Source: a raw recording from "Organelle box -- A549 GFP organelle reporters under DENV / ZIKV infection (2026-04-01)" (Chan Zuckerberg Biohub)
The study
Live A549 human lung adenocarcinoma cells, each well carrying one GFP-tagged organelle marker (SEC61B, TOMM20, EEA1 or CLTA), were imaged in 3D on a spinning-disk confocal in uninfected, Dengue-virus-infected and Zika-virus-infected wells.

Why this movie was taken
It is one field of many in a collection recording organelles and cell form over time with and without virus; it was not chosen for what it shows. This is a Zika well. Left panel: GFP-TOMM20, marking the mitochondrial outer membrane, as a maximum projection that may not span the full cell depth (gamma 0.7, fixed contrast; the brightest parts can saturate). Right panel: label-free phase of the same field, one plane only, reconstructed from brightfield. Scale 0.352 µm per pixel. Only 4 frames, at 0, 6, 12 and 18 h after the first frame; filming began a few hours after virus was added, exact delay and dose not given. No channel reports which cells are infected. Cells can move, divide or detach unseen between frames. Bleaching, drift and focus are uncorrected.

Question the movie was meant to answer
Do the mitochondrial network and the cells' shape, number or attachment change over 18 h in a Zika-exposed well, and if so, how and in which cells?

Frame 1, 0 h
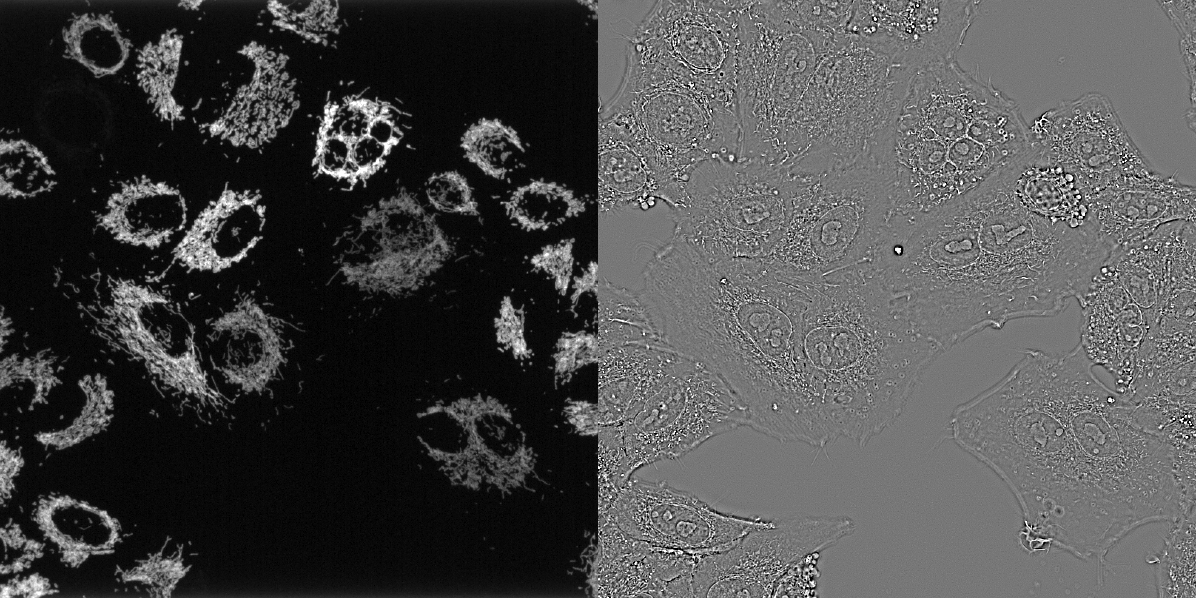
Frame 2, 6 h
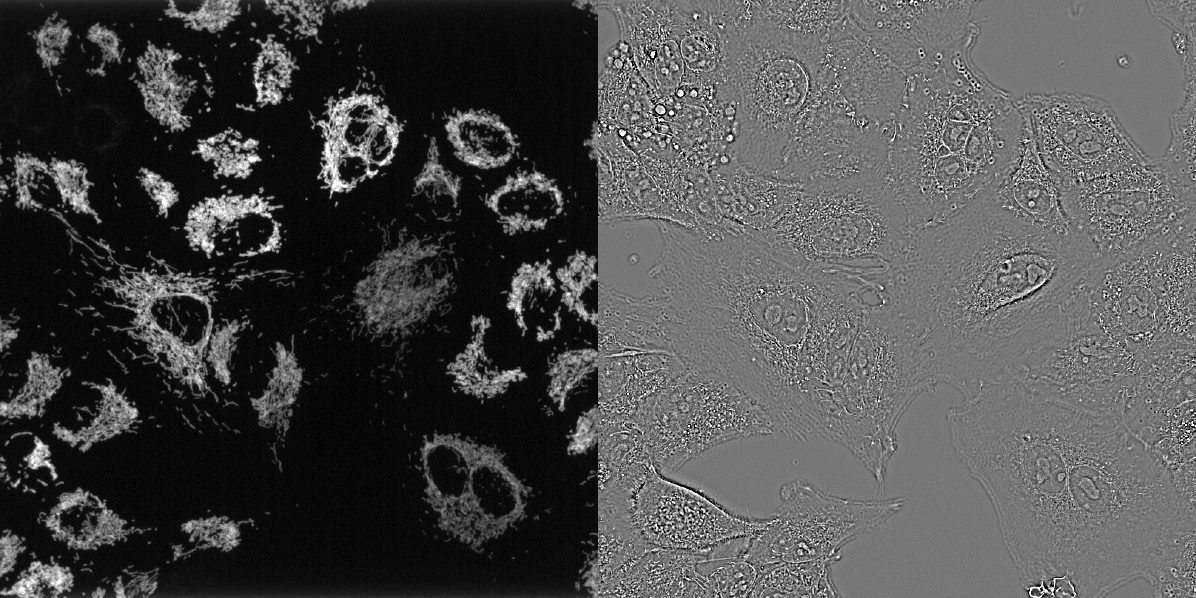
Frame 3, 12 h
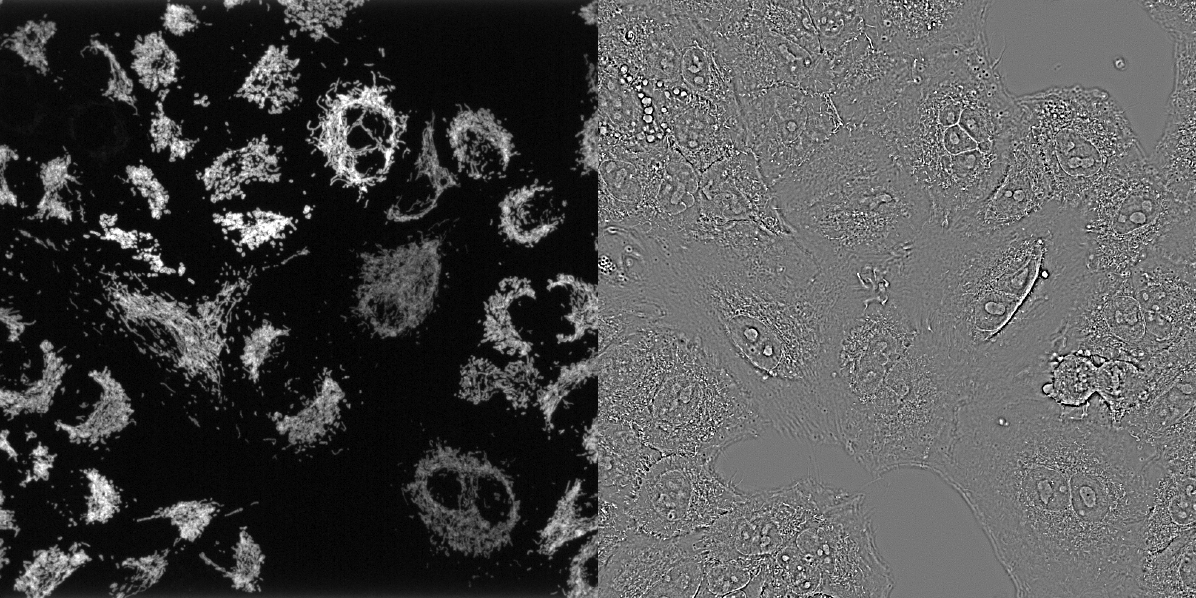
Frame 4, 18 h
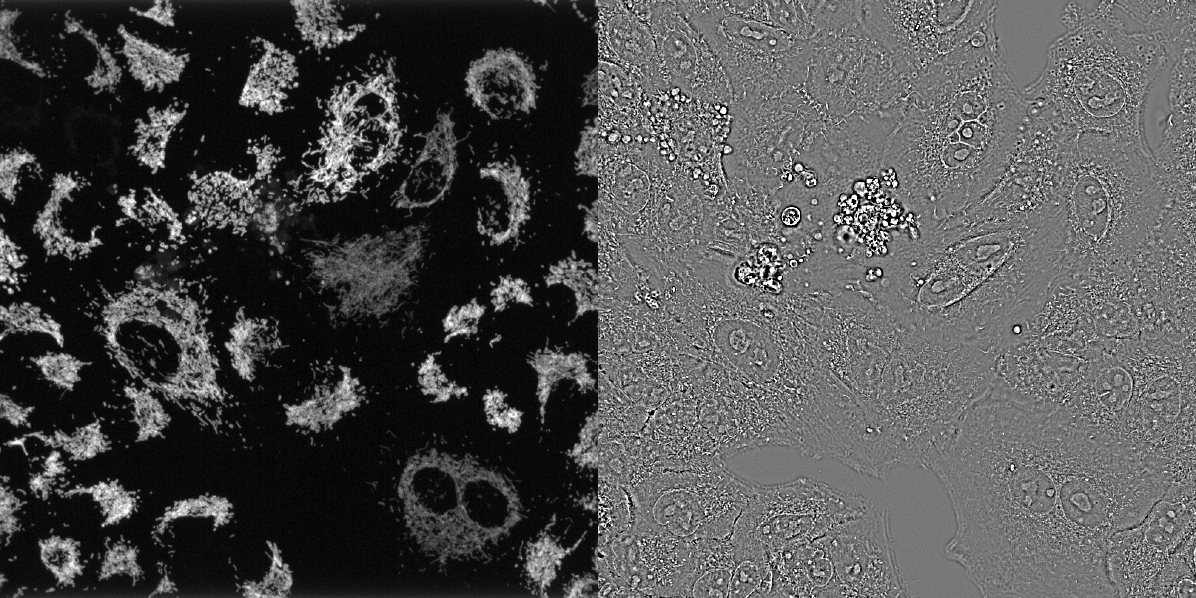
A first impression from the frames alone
The two brightest beaded cells at 12 h match the sites of death at 18 h; they may be related by a recent division. Frames: at 12 h two cells have much brighter, coarser TOMM20 beads than their beaded neighbours. At 18 h the two refractile remains lie close to those two positions, while less bright beaded neighbours survive. At 6 h a large single-ring cell occupied part of this area, and by 12 h more, smaller masses are present. Inference: bright, compacted mitochondria may mark cells already thickening or condensing before death, or high reporter load may itself be harmful. The pair could be daughters of a division between 6 and 12 h, since sister cells often share fate in other work. Lineage cannot be traced across 6 h gaps, and saturation limits brightness comparison.

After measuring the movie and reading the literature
Two unusually bright cells were probably the ones that died
In one Zika-exposed field two of the brightest cells at 12 h were probably the two that were dead fragments at 18 h, but other bright cells lived and a dim cell in another field died, so brightness is not a general warning sign, and whether the two were sisters cannot be told.

The decisive tests, tracking at short intervals, unclipped signal summed over depth, and labels for infection and caspase, cannot be run on four frames. The tests that could be run mostly went against a general rule.

What is seen: at 12 h two masses of GFP-TOMM20 in the upper centre are very bright. The right one is the brightest of 32 regions in its frame (152 against a median of 92) and at the 99.9th percentile of six movies. The left one is in pieces that rank second and fourth; measured as one outline it is no brighter than a surviving neighbour. At 18 h two clusters of refractile blebs lie 25 and 16 px from the nearest 12 h masses, which are these two. Both bright masses are gone, and new GFP haze covers both remains. Rounded and dividing cells show much less haze; a dead cell in a Dengue field shows it, another does not. I infer, at about 80%, that 2 of 2 remains are these 2 cells.

What failed: the coarser beads. Only the right cell has them, and brightening an ordinary neighbour until it clips widens its beads too. A ratio that responds to added blur is not raised in either cell. Compaction also looks weak: the right cell is not unusually solid or filled, and equally solid masses are common in every movie, including the uninfected one. Its footprint fell by 38% only if it is the ring-shaped cell of 6 h.

As a forecast, brightness fails. Only 2 of 46 bright outlier regions were followed by strong remains, and 0 of 35 in the five other movies. A dim cell died in the Dengue field. A multinucleate cell with more total reporter lived through all four frames, which speaks against harm from the reporter. The coincidence within this field is unlikely by shuffling (p=0.0026), but it was picked after the fact and the two neighbouring deaths may be one event.

Untested: why the cells died, whether Zika was involved, and whether they were sisters. A different group at 6 h could equally have supplied the left cell. The projection can brighten overlapping mitochondria, and clipping hides true sums; neither explains the blebs or the haze.

The record has no paper. The nearest opened work reports that TRAIL-treated HeLa cells with more mitochondria are more prone to die and that sisters share fate. What remains new is a two-cell anecdote.

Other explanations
(a) Brightness or compaction forecasts death: about 5% as a general rule. Against: 44 of 46 bright outliers had no strong remains next; 1 dim cell died. For: A and B only.
(b) Reporter load is harmful: about 7%. Against: the multinucleate cell near (355,135) carries 528k-637k, 1.7-2.1 times A's clipped sum, and lives in 4 of 4 frames; bright uninfected cells live. Total load itself was not measured unclipped over z.
(c) Sister pair: about 20%, untestable here. For: extra mass at 12 h; A+B 548k against 418k in the 6 h ring. Against: that is 31% more, where the multinucleate cell gains 9-11% per interval; the left group at 6 h (285k) can equally supply B; B lies about 110 px from A; no mitotic figure seen.
(d) Remains belong to other cells or drifted in: about 15%. For: the 0 h cluster near (465,190) is gone at 6 h. Against: 2 of 2 haze and loss.
(e) Chance coincidence of bright and dying: not excluded; p=0.0026 is post hoc, with two neighbouring deaths that may be one event.
(f) Display: clipping flattens A's brightness, so does not create its rank, but it explains much of its apparent coarseness. A maximum projection can brighten thick or overlapping mitochondria.

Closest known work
Nearest: PMC5785974 (opened): in tracked HeLa under TRAIL, cells with more mitochondria (summed MitoTracker Green) are more prone to die, and most sisters share fate. Same: per-cell mitochondrial signal against later death, and the sister idea. Differs: summed signal, many tracked cells, a known death signal, no virus. Left as new here: only a two-cell anecdote in a Zika well.
PMC4673287 (opened): TRAIL makes mitochondria punctate and clustered in tumour cells, A549 included, with apoptosis; untreated A549 are already moderately fragmented, so beads are not special.
PMC8835529 (opened): one-sided perinuclear clustering linked to tumour-cell death.
PMC6851089 (opened): fragmentation follows BAX recruitment within tens of minutes.
PMC6299096 (opened): sister death times correlate 0.64 under cisplatin, not through proximity.
PMC7785723 (opened) and PMC7381349 (opened): Zika fragments mitochondria in neural and RPE cells, fixed, no later fate.
PMC7349056 (opened): wild-type A549 confluency unaffected by low-dose Zika over 6 days, which weakens blaming the virus.

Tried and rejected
Brightness as a death sign: 44 of 46 bright outliers had no strong remains next. Coarseness: width is inflated by clipping; the ratio, shown to respond to added blur, is not raised. Blur is not a perfect stand-in for swelling. Compaction: solidity and filled fraction are not extreme. A rise in total TOMM20: not seen if A is the 6 h ring. Haze as a universal death sign: missing over one of two DENV1_3 clusters and over 0 h debris, so it speaks only for GFP-positive remains. Automatic refractile detection also picks up dividing and rounded cells, so deaths were read by eye. Lineage: not resolved. Could not be run: unclipped sum over z, 10 min tracking, caspase and infection labels.

